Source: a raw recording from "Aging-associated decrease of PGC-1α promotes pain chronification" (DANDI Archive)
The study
The authors ask whether ageing affects how likely pain after an injury is to become chronic in mice, and what part the metabolic regulator PGC-1α plays. In the paper, neurons of the hindlimb somatosensory cortex were followed by two-photon calcium imaging in awake, resting mice before and after a nerve constriction injury.

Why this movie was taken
It is one of two deposited recordings with the same subject id, from a collection made to compare neuronal activity across conditions. Its group and injury state are not given, and no stimulus is recorded. Labels (18-month-old male, hippocampal CA1, GCaMP6s) are partly placeholders; the paper used GCaMP6f or jRGECO1a in cortex, so age, region and indicator are uncertain. The indicator brightens as calcium rises. Left: fluorescence, fixed contrast. Right: dF/F against each pixel's 25th percentile in this clip, from -15.2% (black) to +63.5% (white), dim pixels damped. The clip is an excerpt (raw frames 1217-1756 of 1823), 0 to 89.34 s, 180 frames about 0.5 s apart, each averaging 3 raw frames, so faster changes are blurred. Smoothed and enlarged 3-fold; displayed pixels 1.01 µm, each panel about 390 µm wide. No motion or bleaching correction. The view may be rotated or mirrored.

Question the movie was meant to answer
Which neurons, if any, change calcium without a recorded stimulus, when, how strongly, and are changes shared between cells?

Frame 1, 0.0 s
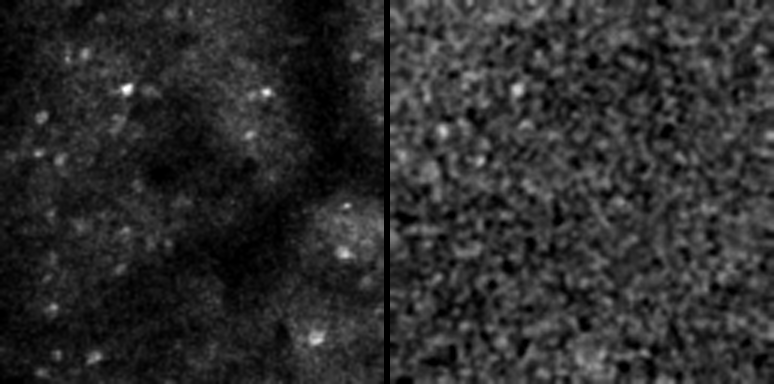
These are cortical neurons, if the paper's account holds, seen through a calcium indicator in a resting mouse. When a neuron fires, voltage-gated channels let calcium in, the indicator binds it and brightens, and pumps and buffers then clear the calcium. The glow outlasts the spikes: in mouse cortex GCaMP6 signals halve in about 0.15 to 2 s, depending on variant and expression [PMC4177405]. A soma's brightening therefore reports recent spiking indirectly, and single spikes may be missed. Without a recorded stimulus, changes here would reflect ongoing activity from local recurrent circuits, long-range input or behavioural state. The recording can show which cells join in and whether they do so together, but not how injury or age alters this.

At the start the population is mostly quiet. A scattered minority of compact, soma-sized bodies stands out from hazy neuropil, the mesh of axons and dendrites. Their steady brightness may reflect high indicator expression, resting calcium or focal depth as much as firing. The dark bands between them are probably blood vessels or their shadows. The brightest cell in the upper-left group sits about 30% above its own baseline while the neuropil around it does not, so it may be active or decaying from an earlier event. A few other weak spots nearby are hard to separate from the grain. No shared activation is evident.

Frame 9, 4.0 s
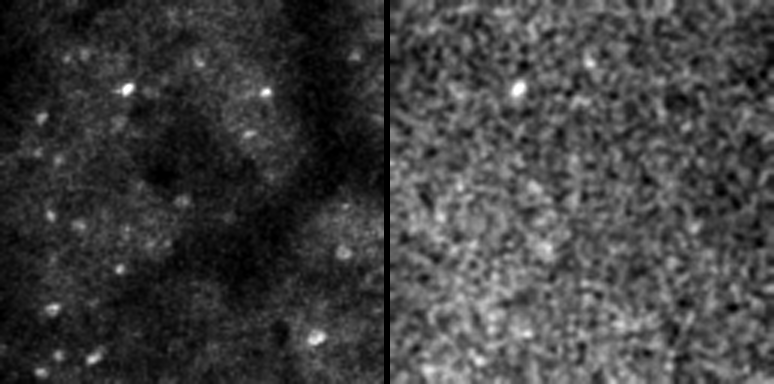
The brightest upper-left neuron fires at least twice in four seconds, probably in short bursts. Its calcium climbs from about 30% to 54% at 0.5 s, so the modest rise at the start was probably an onset rather than a decay. It then falls over two to three seconds, as pumps and buffers would clear it, with a slight excess remaining until a jump to 57% at 4.0 s.

This second rise is less private. A fainter cell toward the top centre brightens too, as does a cell at the bottom left that was already weakly raised at 1.5 to 2.5 s, and neuropil rises diffusely, most in the lower left. A weaker diffuse rise also accompanied the first peak. Neuropil signal pools many axons and dendrites, so this could be shared input or a brief change in arousal. However, somata and the neuropil around them brighten in similar proportion, as they would if movement or an optical change altered how brightly the tissue is imaged. The upper-left cell's rise stands far above the haze; the shared part is unproven.

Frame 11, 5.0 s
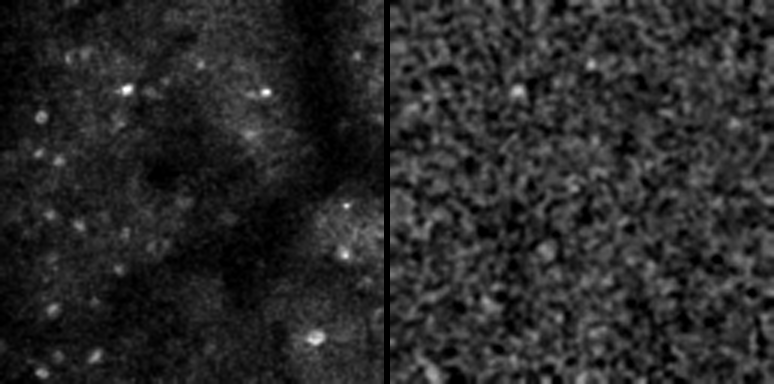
The shared rise collapses within half a second, while three individual neurons carry on, so their calcium signals probably reflect their own firing. The upper-left neuron is still 49% above baseline at 4.5 s and 25% by 5.0 s, while the tissue around it is flat. The top-centre cell keeps its excess as the diffuse signal falls, peaks at 4.5 s and is much weaker by 5.0 s. Its overlapping transient is therefore hard to blame on the brief field-wide rise, though cells active together once do not show a connection or common input.

The bottom-left cell behaves the same way: it stays high at 4.5 s and is still raised at 5.0 s with its surroundings at baseline. That lag suits calcium clearance after spiking. The neuropil drops faster than any of these somata. This is quick for a population calcium signal, though not too quick for a fast indicator, so tissue movement is favoured over a population wave without excluding brief shared input.

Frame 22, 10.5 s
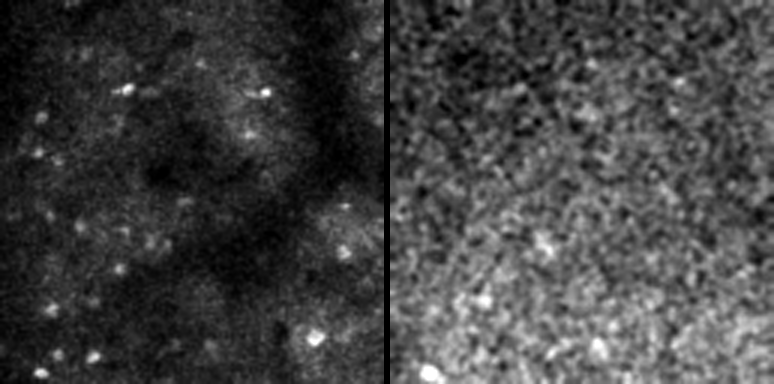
The upper-left neuron keeps firing intermittently on its own, and then a different, more widespread rise appears without it. Its calcium declines to baseline by 6.5 s, jumps to 44% at 8.0 s, falls to 17% by 8.5 s, and reaches 53% at 9.5 s with almost no change around it, which best fits private bursts. The 8.0 s rise is slightly less secure because haze in the upper field is falling at the time, but it stands about 35% above that haze.

The bottom-left cell begins its own rise at 9.5 s, when the tissue around it is still near baseline, and climbs to the bright end of the display by 10.5 s. By then neuropil is up across the lower half and several other lower somata stand above it, including a small lower-left cell, while the upper-left neuron is fading. Shared synaptic input or a change in arousal could recruit the later cells together. But the haze itself rises in two steps within a second and spares the upper field, so tissue movement is at least as likely. The bottom-left cell's head start and its large excess over the haze make firing the best reading for that cell.

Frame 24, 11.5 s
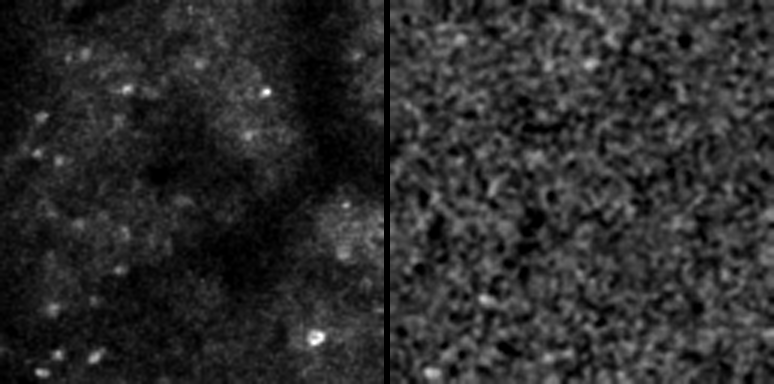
The shared rise subsides within about a second, while the bottom-left neuron keeps a calcium signal of its own. The lower neuropil has lost most of its excess by 11.0 s, yet this soma is still at 54% and remains near 27% at 11.5 s. That lag strengthens the case that it fired around 10.5 s and is now clearing calcium through pumps and buffers. A smaller lower-left cell shows the same lag, at 30% and then 23% over a flat surround, so it probably fired too. The top-centre cell rises modestly to about 25% with little haze around it. The upper-left neuron is quiet.

Not every cell recruited at 10.5 s behaves this way. The one near the middle fades with the haze and is at baseline by 11.5 s, so its rise may belong to the diffuse change rather than to its own firing. Movement or an optical change probably explains much of that shared component, though brief common input remains possible.

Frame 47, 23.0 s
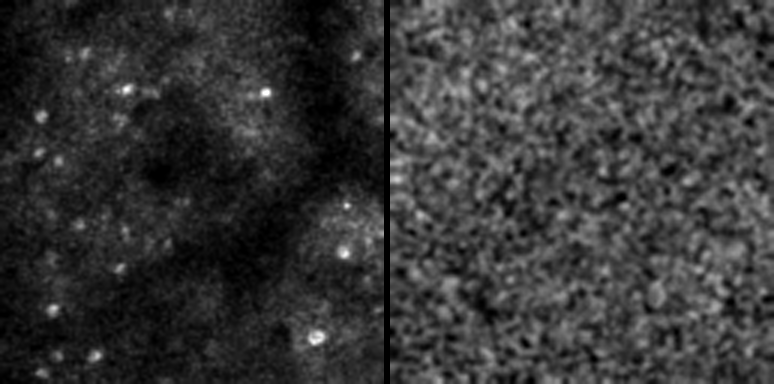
Three neurons fire repeatedly during this stretch, on partly separate schedules. The bottom-left cell scarcely clears its calcium: it is near 50% at 12.0 and 13.5 s, never falls below about a quarter above baseline, reaches 54% at 17.5 s and returns to near baseline by 19.0 s. Seven seconds of raised signal suggests repeated bursts. The upper-left neuron peaks at 14.0, 18.5 and 22.0 s, each time by more than 40%, then declines over one to two and a half seconds. With its earlier peaks, it is bursting roughly every four seconds. The top-centre cell is high at 13.5 s and again at 15.5 s, and its faint excess at 11.5 s now looks more like real activity.

These differing schedules argue against one shared drive or focal shift controlling all three. A bright soma left of and below the centre is also raised from 17.0 to 19.0 s, and the outer edge of the right-hand patch brightens sharply at 21.5 s, fading over a second. Diffuse neuropil rises come and go, as at 19.0 s, when the upper-left cell is still clearing calcium, and most of that haze is gone half a second later. Movement or weak common input remains possible for these.

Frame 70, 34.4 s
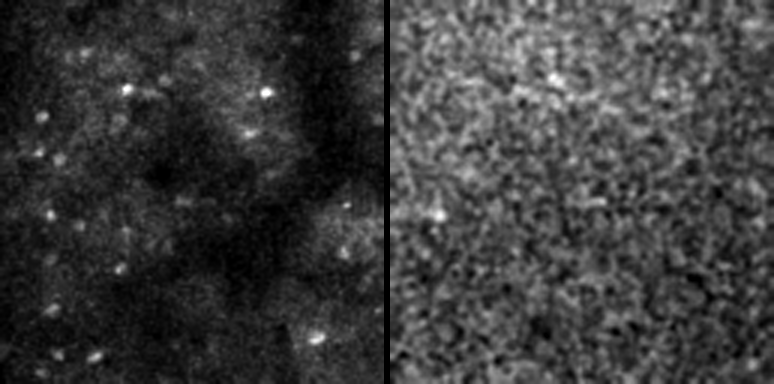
The most active neuron falls silent for several seconds, then it and a few others fire within a broader change across the tissue. From 24 to about 31 s the upper-left neuron stays at or below its surroundings; the only clear cellular event is a lower-left soma at 28.4 s, up 40% and fading over the next second. The upper-left neuron then rises from 32.0 s to 51% at 32.9 s, when the field around it is at baseline, which best fits a burst.

A different neuron about 40 µm from it, not the earlier top-centre cell, is raised at 32.4 s and again, to 48%, at 34.4 s. A left-side soma is weakly raised near 32 s, returns to baseline and reaches 42% at 34.4 s. A fainter body above the upper-left neuron is high only at 32.4 s. The outer edge of the right-hand patch stays raised from 31.4 to 32.4 s, longer than a flicker, so it too may be active. Their different timing argues against one synchronous burst.

The neuropil background rises and falls around 25 to 27 s, favours the lower field at 30.4 s and the upper field at 32.4 s. A travelling change in input could do this, but such fast reversals suit tissue movement better.

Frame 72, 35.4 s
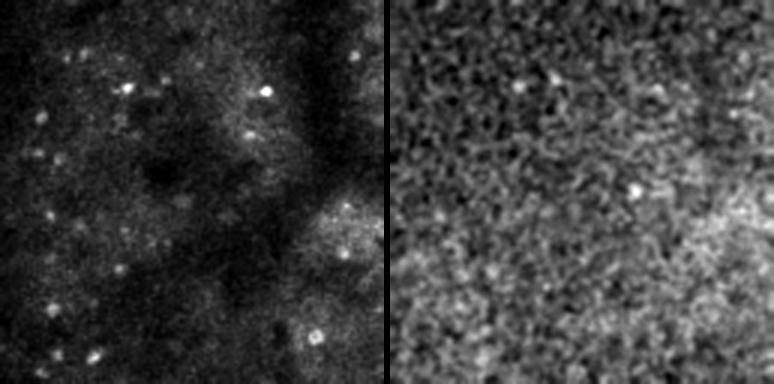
Two neighbouring neurons are bright together while the left-side neuron clears its calcium. The upper-left neuron, already active since 32 s, reaches 48% at 34.9 s and falls to 31% by 35.4 s. The neighbour about 40 µm away holds near 48% from 34.4 to 34.9 s although the haze around it drops by half, so its signal is its own, and it then fades in step. Each rose at different moments earlier in this episode, so the overlap could be chance or brief common input. The left-side soma stays raised at 34.9 s and is weaker by 35.4 s, with little change in its surround, a decay that supports firing.

As these fade, a compact signal appears near the centre-right beside the dark band, at 50% where there was nothing half a second earlier. It may be a dim neuron starting to fire, or one moving into focus. Neuropil rises first at lower right, then across the lower field, while the upper left sinks. That opposition is more easily produced by tissue movement than by neuronal input.

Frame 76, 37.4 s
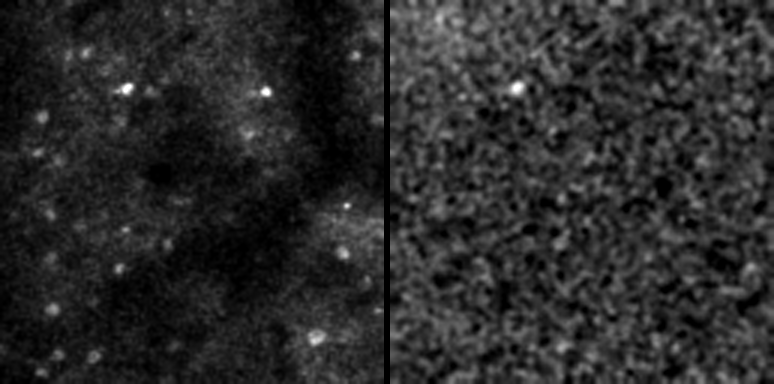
The upper-left neuron fires again, probably in a short burst, this time without its neighbour. Its calcium falls to 10% by 36.4 s and stays low until it jumps to 46% at 37.4 s, with the tissue around it flat. The neighbour about 40 µm away still carries a calcium excess near 28% at 35.9 s, then goes quiet and does not join. Their shared brightness at 34.9 s therefore looks more like chance overlap or brief common input than a fixed pairing.

The compact centre-right signal at 35.4 s is gone half a second later, faster than the decay of the established cells. This weakens the idea of a neuron starting to fire, though a very brief event seen by a fast indicator is not excluded. The outer edge of the right-hand patch brightens to 40% at 36.9 s, as it did at 21.5 and 31.4 s, so this spot recurs and may belong to an active cell or process.

The lower neuropil excess collapses by 35.9 s and the field is nearly flat at 37.4 s, so the upper-left burst owes little to the background.

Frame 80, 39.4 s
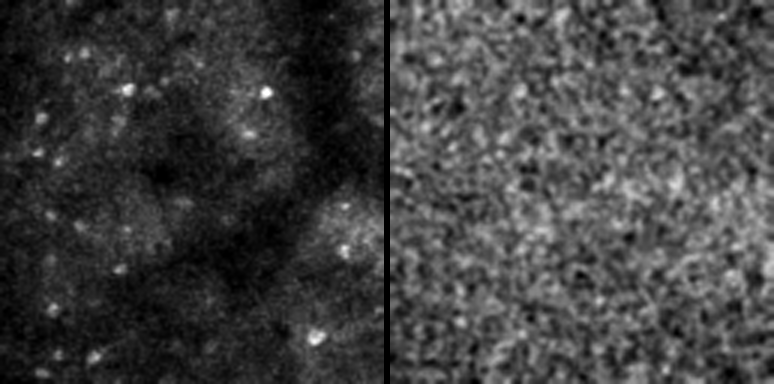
The upper-left neuron clears most of its calcium within about a second and then probably fires again inside a wider rise. Its soma falls from 46% at 37.4 s to 14% at 38.4 s, a decay like its earlier events that supports a short burst. At 38.9 s it is back at 39% and at 39.4 s still 33%, more than 20% above the haze around it, so renewed spiking is likely. The neighbour about 40 µm away is also moderately raised at 38.9 s, which leaves brief common input possible.

Neuropil rises first in the upper field at 38.4 s and 38.9 s and reaches the centre and lower right by 39.4 s. Unlike the earlier opposed changes, most of the field is now up together. Shared input or arousal is possible, but so is movement that brightens the whole tissue.

The elongated signal at the edge of the right-hand patch is strong at 38.4 s, when its surroundings are flat, and still raised at 38.9 s. Recurring at the same place, it is more likely a brief event in a process or small cell than noise.

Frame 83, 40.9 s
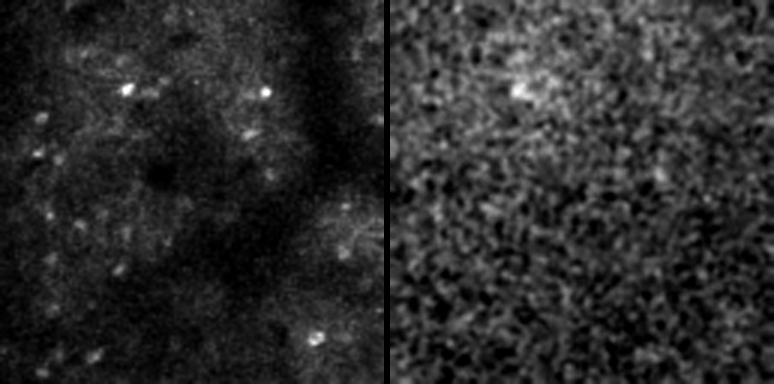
The upper-left neuron probably fires another short burst by 40.9 s, after the broad rise has broken up. Its calcium is down to 11% at 39.9 s and shows no excess over the haze at 40.4 s, so this is a separate event from the one at 38.9 s. A soft halo of raised neuropil surrounds the soma; this could include its own dendrites, but upper-field movement or blur could also produce it. The soma looks dim at 40.4 s while the haze is high, so movement may add to the jump, but at 51% against a halo of 17% it is well above it.

The broad neuropil rise mostly collapses within half a second, returns in the upper field at 40.4 s and then weakens as the lower field sinks below baseline. This speed and renewed opposition favour tissue movement over shared input, weakening the case made at 39.4 s. The left-side soma that was active at 34.4 s is raised again at 40.4 s, more weakly, and a faint centre-right spot at 40.9 s remains uncertain.

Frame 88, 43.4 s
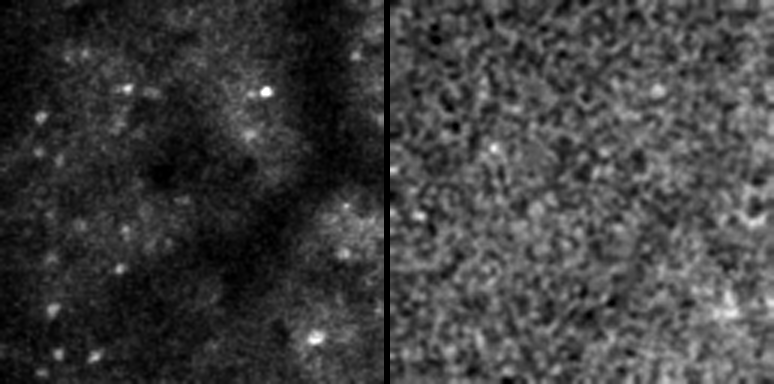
The upper-left neuron clears its calcium and falls silent, which supports the burst inferred at 40.9 s. Its soma stays near 30% at 41.4 and 41.9 s, after the surrounding halo has gone, falls to 23% at 42.4 s and is close to its surroundings by 43.4 s. This two-second persistence suits calcium removal better than a passing focal shift, which may have produced much of the halo.

No other neuron clearly takes over. The bright soma beside the broad dark band shows a slight compact excess at 42.9 s and a clearer one at 43.4 s, perhaps weak spiking, but the haze rises too. The recurring spot at the right-hand patch edge brightens at 43.4 s. Isolated left-side spots at the same time remain uncertain.

Neuropil rises in the lower field at 42.4 s, drops by 42.9 s, then climbs across the field by 43.4 s, most at lower right, where the bright patch lies beside the lower-right soma, not on it. Tissue movement fits these quick reversals best; brief shared input remains possible.

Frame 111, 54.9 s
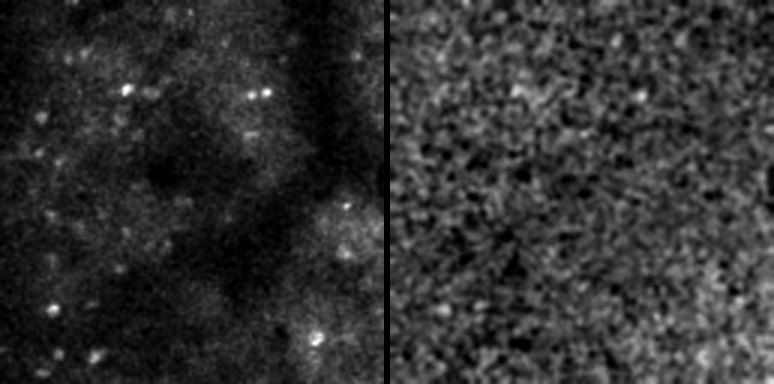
Neurons in the lower-left group become active together, and two of them do so twice, which is the best sign so far of shared activity. A small cell there leads, at about 50% from 44.4 s, and by 45.4 s three compact neighbours stand above a haze that stays low between them. The leader fades within a second and the group's excess is largely gone by 46.9 s, consistent with calcium clearance. At 52.4 s the same small cell rises first again, and by 52.9 s it and the neighbouring bright soma are both above 50%, without the lower two; they subside by 54.4 s, with only the bright soma weakly raised at 54.9 s. A focal shift should favour the whole corner, so the selective repeat and repeated lead suggest firing, probably from common input, though the smaller signal could be a process of its neighbour.

The edge of the right-hand patch is active too, at 43.9 s during a brief brightening of the whole field, at 49.4 to 50.4 s against a quiet surround, and at 53.9 to 54.4 s. By 54.9 s the upper-left neuron is raised again, to about 30%, its first clear activity in over ten seconds. A small cell beside the bright soma at the dark band also shows a faint excess. Meanwhile the neuropil excess alternates between the lower and upper fields, still best explained by movement.

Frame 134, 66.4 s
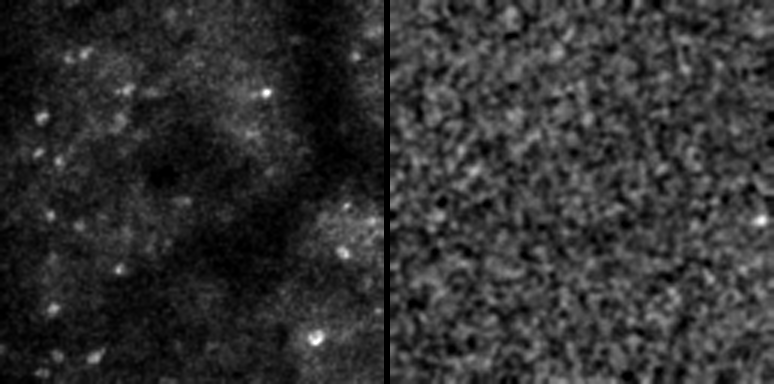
The bottom-left neuron fires a clear burst, then the population becomes quieter within a broad rise. This cell, largely silent for half a minute, is at 37% at 55.4 s and 48% at 56.4 s with its surround much lower, and back near baseline by 56.9 s. The lower-left bright soma is raised with it at 55.4 s. The upper-left neuron declines unevenly to baseline by about 57 s, as expected if it is clearing calcium.

At 60.9 s the upper-left neuron jumps to 40%, with haze at 15%, and is at baseline half a second later. That is faster than its usual decay, so weak firing and a brief movement are both possible. By 62.4 s the haze covers most of the field, strongest in the upper part. A cell beyond the dark band reaches 51% and is still 35% at 62.9 s when its surround has fallen, so it probably fired. Shared input or arousal could drive the broad change; movement could too.

A small cluster brightens near the top at 64.4 s only, over a faint body, and may be neuronal processes or movement. The lower-left bright soma rises briefly at 65.9 s, and at 66.4 s the recurring spot at the edge of the right-hand patch brightens alone against a quiet field, best read as renewed firing.

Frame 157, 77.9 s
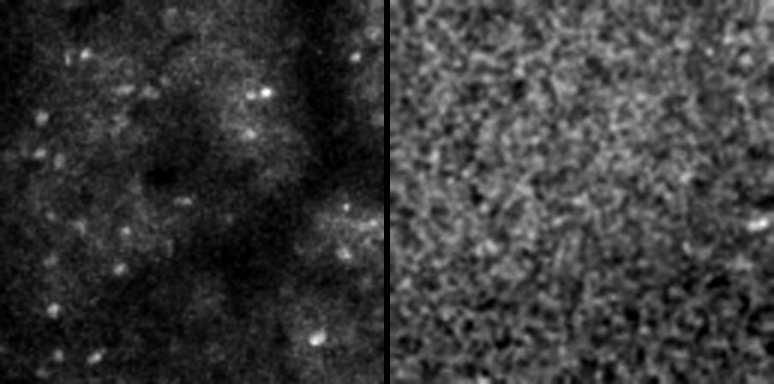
The neurons fire sparsely here. The cell beyond the dark band has the longest activity: it is raised from 67.4 s, peaks at 47% at 69.9 s and nears baseline by 71.4 s, then rises more weakly between 74.4 and 75.9 s. Four seconds of raised signal, outlasting the changes in haze around it, suggests repeated spiking. The lower-left bright soma is active at 66.9 and 67.4 s and clears over the next second or so.

The spot at the outer edge of the right-hand patch loses its 66.4 s excess within a second or so, as calcium clearance would allow, and is strong again at 77.9 s while nearby tissue is not. This recurrence strengthens the case for firing. The second signal is elongated, so it may include a process or adjacent cell, or be stretched by movement. A spot inside the right-hand patch, up only at 70.4 s, remains unproven. The upper-left neuron is silent, and from 69 to 77 s lies mostly 5 to 15% below its own reference level, so this is true quiet for it rather than steady firing.

The whole field brightens at 67.4 s and half of that is lost within half a second; it sinks below baseline at 71.9 s, and then the excess switches between upper and lower fields several times before favouring the upper field at 77.9 s. Movement explains this better than a population wave.

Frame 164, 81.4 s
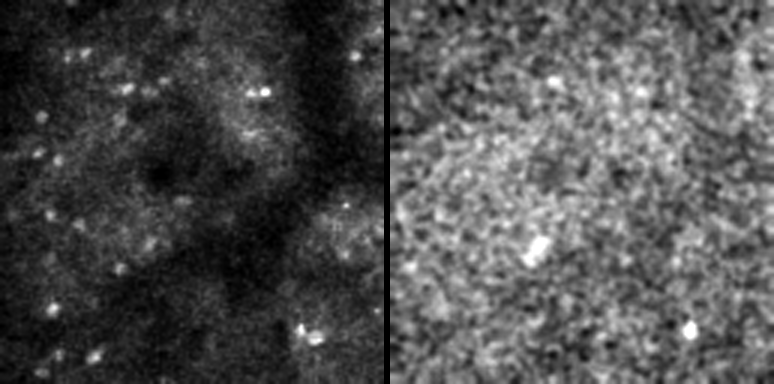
At 81.4 s several neurons probably fire together as neuropil brightens across the whole field, the largest shared rise so far, about 20% in both halves. A neighbour of the lower-right soma goes from inconspicuous to a bright, compact body at 63%. The soma beside it stays in place without a matching rise, so a sideways shift or regional brightening explains this poorly. In the lower centre-left a strong, elongated signal appears over a faint body, perhaps a soma with a process or two adjacent cells. The small cell beside the bright soma at the dark band, the cell beyond that band and the neuron about 40 µm from the upper-left one also stand at least 20% above their own surroundings. Common input or a change in arousal could do this. Movement could brighten the whole tissue, but it should not pick out a few scattered cells so strongly. No onset yet has a decay to confirm it.

Before this, the spot at the right-hand patch edge stays active, reaching 50% at 78.4 s, and loses its excess by 78.9 s, supporting firing. Structures at the top margin rise at 79.9 and 80.4 s, then fade. The neuron 40 µm from the upper-left one is weakly raised at 80.4 s before its stronger rise at 81.4 s. The upper-field haze at 78.4 s collapses within half a second, again suggesting movement.

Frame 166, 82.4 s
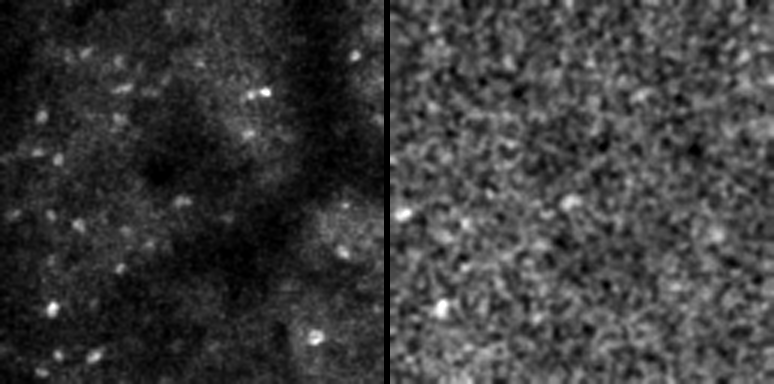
The shared rise lasts a second and ends, leaving several neurons with calcium signals of their own. At 81.9 s the haze is still about 20% and at least seven somata stand well above it, including the lower-left bright soma at 62%, a fainter cell near the left edge, the small cell beside the bright soma at the dark band, and the top-centre cell. By 82.4 s neuropil has halved. The lower-left soma is still at 53% and the left-edge cell at 43%, each over a surround near 10%, so calcium from recent spiking is likely, perhaps with common input. A central body, highest at 81.9 s, is also still raised at 82.4 s and is probably clearing calcium.

The two most striking cells of 81.4 s now fade. The lower centre-left signal falls from 61% to 54% and 29%, and the neighbour of the lower-right soma from 63% to 39% and 21%, in both cases remaining somewhat above their surroundings. That is compatible with clearance after a burst; the second fades fast, as a fast indicator could show, though brief movement is not excluded. The small cell by the dark band and the top-centre cell fade from their 81.9 s peak by 82.4 s. Cells scattered across the field joining within half a second make this the strongest case so far for shared activation, though the whole-field brightening keeps movement possible.

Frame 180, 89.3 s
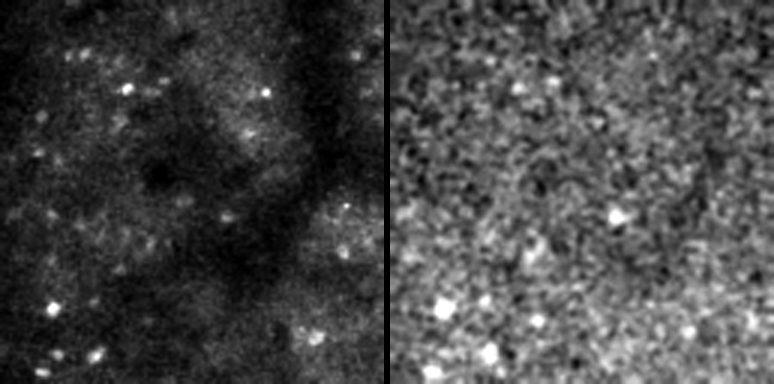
The upper-left neuron enters its most sustained active episode, while the lower-left soma fires on a partly separate schedule. The upper-left cell jumps from near baseline to over 60% by 83.4 s, reaching the bright end of the display, and never falls below about 44% through 89.3 s. That far outlasts its usual one-to-two-second decay, so repeated bursts are likely. An adjacent cell about 23 µm away is raised at 85.3 and 85.8 s and again from 87.3 s; the neuron 40 µm away joins around 83.5 s and from 87.8 s. Upper haze rises sharply at 85.3 s and the tissue shifts sideways by about a micrometre near 87 s, so movement may contribute to these neighbours. The lower-left soma fades to 25% at 83.4 s, rises again to 53% by 84.3 s and stays raised while the lower field is dim, which regional brightening explains poorly.

The cell below the bright soma at the dark band is raised repeatedly, at 85.3, 86.8 and 87.8 s, and the right-hand patch edge is active at 82.9 to 83.4 s and at 85.3 s. From 87.8 s activity widens: the lower-left cells climb together, a centre-right cell and the neighbour of the lower-right soma reach 55% or more by 88.8 s, and the bottom-left cell reaches 59% at 89.3 s. Lower neuropil rises with them, so shared input and movement remain unresolved as the clip ends without a decay.

